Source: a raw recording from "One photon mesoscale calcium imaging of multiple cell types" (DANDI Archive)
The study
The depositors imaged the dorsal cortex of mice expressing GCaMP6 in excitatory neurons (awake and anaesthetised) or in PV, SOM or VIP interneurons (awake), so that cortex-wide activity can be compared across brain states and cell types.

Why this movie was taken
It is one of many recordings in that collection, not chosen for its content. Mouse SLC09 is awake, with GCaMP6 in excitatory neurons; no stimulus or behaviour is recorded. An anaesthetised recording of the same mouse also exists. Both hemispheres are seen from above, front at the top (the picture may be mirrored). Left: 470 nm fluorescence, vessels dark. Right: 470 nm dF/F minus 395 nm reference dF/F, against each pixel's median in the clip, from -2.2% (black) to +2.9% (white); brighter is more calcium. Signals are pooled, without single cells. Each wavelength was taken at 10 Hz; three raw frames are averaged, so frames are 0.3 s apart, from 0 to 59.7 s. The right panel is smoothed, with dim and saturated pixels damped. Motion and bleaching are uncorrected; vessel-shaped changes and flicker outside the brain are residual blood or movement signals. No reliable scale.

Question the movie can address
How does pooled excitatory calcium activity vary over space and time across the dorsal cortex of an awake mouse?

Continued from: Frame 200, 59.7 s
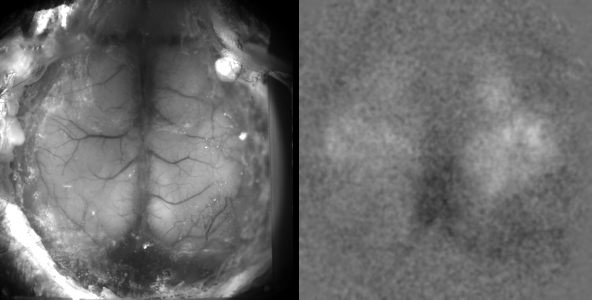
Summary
The excitatory neurons of the dorsal cortex work as linked areas, probably coordinated by thalamic and neuromodulatory drive plus callosal and long-range cortical connections. Retrosplenial and visual cortex began below their clip medians (0 s). Posterior activations then recurred throughout: mainly retrosplenial at 1.2 s, bilateral at 3.0 s, one-sided at first at 13.5 s and bilateral by 13.8 s, and again at 17.4, 19.2, 22.5, 28.5, 33.3, 36.6, 39.0, 39.6 to 39.9, 41.7, 43.8, 48.6, 53.1 and 59.1 s. Most collapsed within 0.3 to 0.6 s; the 28.5 s one lasted to 30.3 s. The last grew from a retrosplenial surge at 58.5 to 58.8 s. Lateral, probably somatosensory, areas often acted separately, as at 2.7 and 19.8 s, and anterolateral sensorimotor cortex sometimes opposed posterior-medial cortex (15.9, 43.2, 57.0 s).

Broad lows also occurred, deepest at 23.4, 38.1 and 15.3 s after the opening. Strong activity from 28.5 s, with probable movement, preceded a low with branching vessel lines at 30.6 s, probably a blood response. The movie ended with retrosplenial cortex low and lateral sensory areas active, more strongly in one hemisphere (59.7 s). These are deviations from each pixel's median, so a low is not silence.

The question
The movie answers this partly. It clearly shows that pooled calcium varies by area and regroups within fractions of a second. Bilateral symmetry depends on the area: the two retrosplenial cortices move almost identically over the minute (correlation 0.98), the lateral areas much less (0.51). Other work in awake mice likewise finds bilateral fluctuations strongest near the midline (PMC6510533). Retrosplenial and anterolateral cortex usually share a sign, yet oppose each other in about a third of the moments when both are clearly off median, and tend to oppose once the cortex-wide average is removed, so a shared fluctuation overlies a flexible opposition.

It does not show causes: behaviour was not recorded, area names are inferred from position, and single cells are not resolved. Blood contaminates many lows. Comparing uncorrected with corrected fluorescence, absorption rises most strongly in parietal and visual cortex about 1 s after activity, and the lows at 0, 15.0, 23.4, 30.6, 40.8 (parietal) and 56.4 s coincide with it. The 38.1 s low largely does not. One minute from one mouse cannot establish how typical these patterns are.

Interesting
1. A posterior activation sometimes ended medially first, entered a posterior-medial low and rebounded (14.4 to 17.4, 40.2 to 41.7 s; 56.4 to 59.1 s shows the low and rebound). This could be a recurring network motif. Confidence is low to moderate, because these lows fall when blood absorption peaks. Test by detecting such events across the full recording with haemodynamic regression, then silencing retrosplenial cortex.

2. Blood absorption followed calcium by roughly 0.9 to 1.2 s in parietal and visual cortex, and branching vessel lines emerged about two seconds into the sustained 28.5 s activation. The anaesthetised recording of the same mouse shows no such lag on average across the cortex. This suggests neurovascular coupling, perhaps amplified by arousal or movement. Confidence is moderate: the reference is inferred, and the vessel lines come from one clear event. Test with simultaneous reflectance imaging of haemoglobin and body tracking.

3. Homologous lateral areas can separate in time, and their side bias reverses (2.1 versus 2.7 s; 19.5 versus 19.8 s). One-sided whisker or thalamic input, or weaker callosal traffic, could explain it; in awake mice whisking lowers callosal activity and decorrelates the two barrel cortices (PMC8253780). The separation is fairly certain, its cause is not. Test with bilateral whisker video, whisker trimming and callosal silencing.

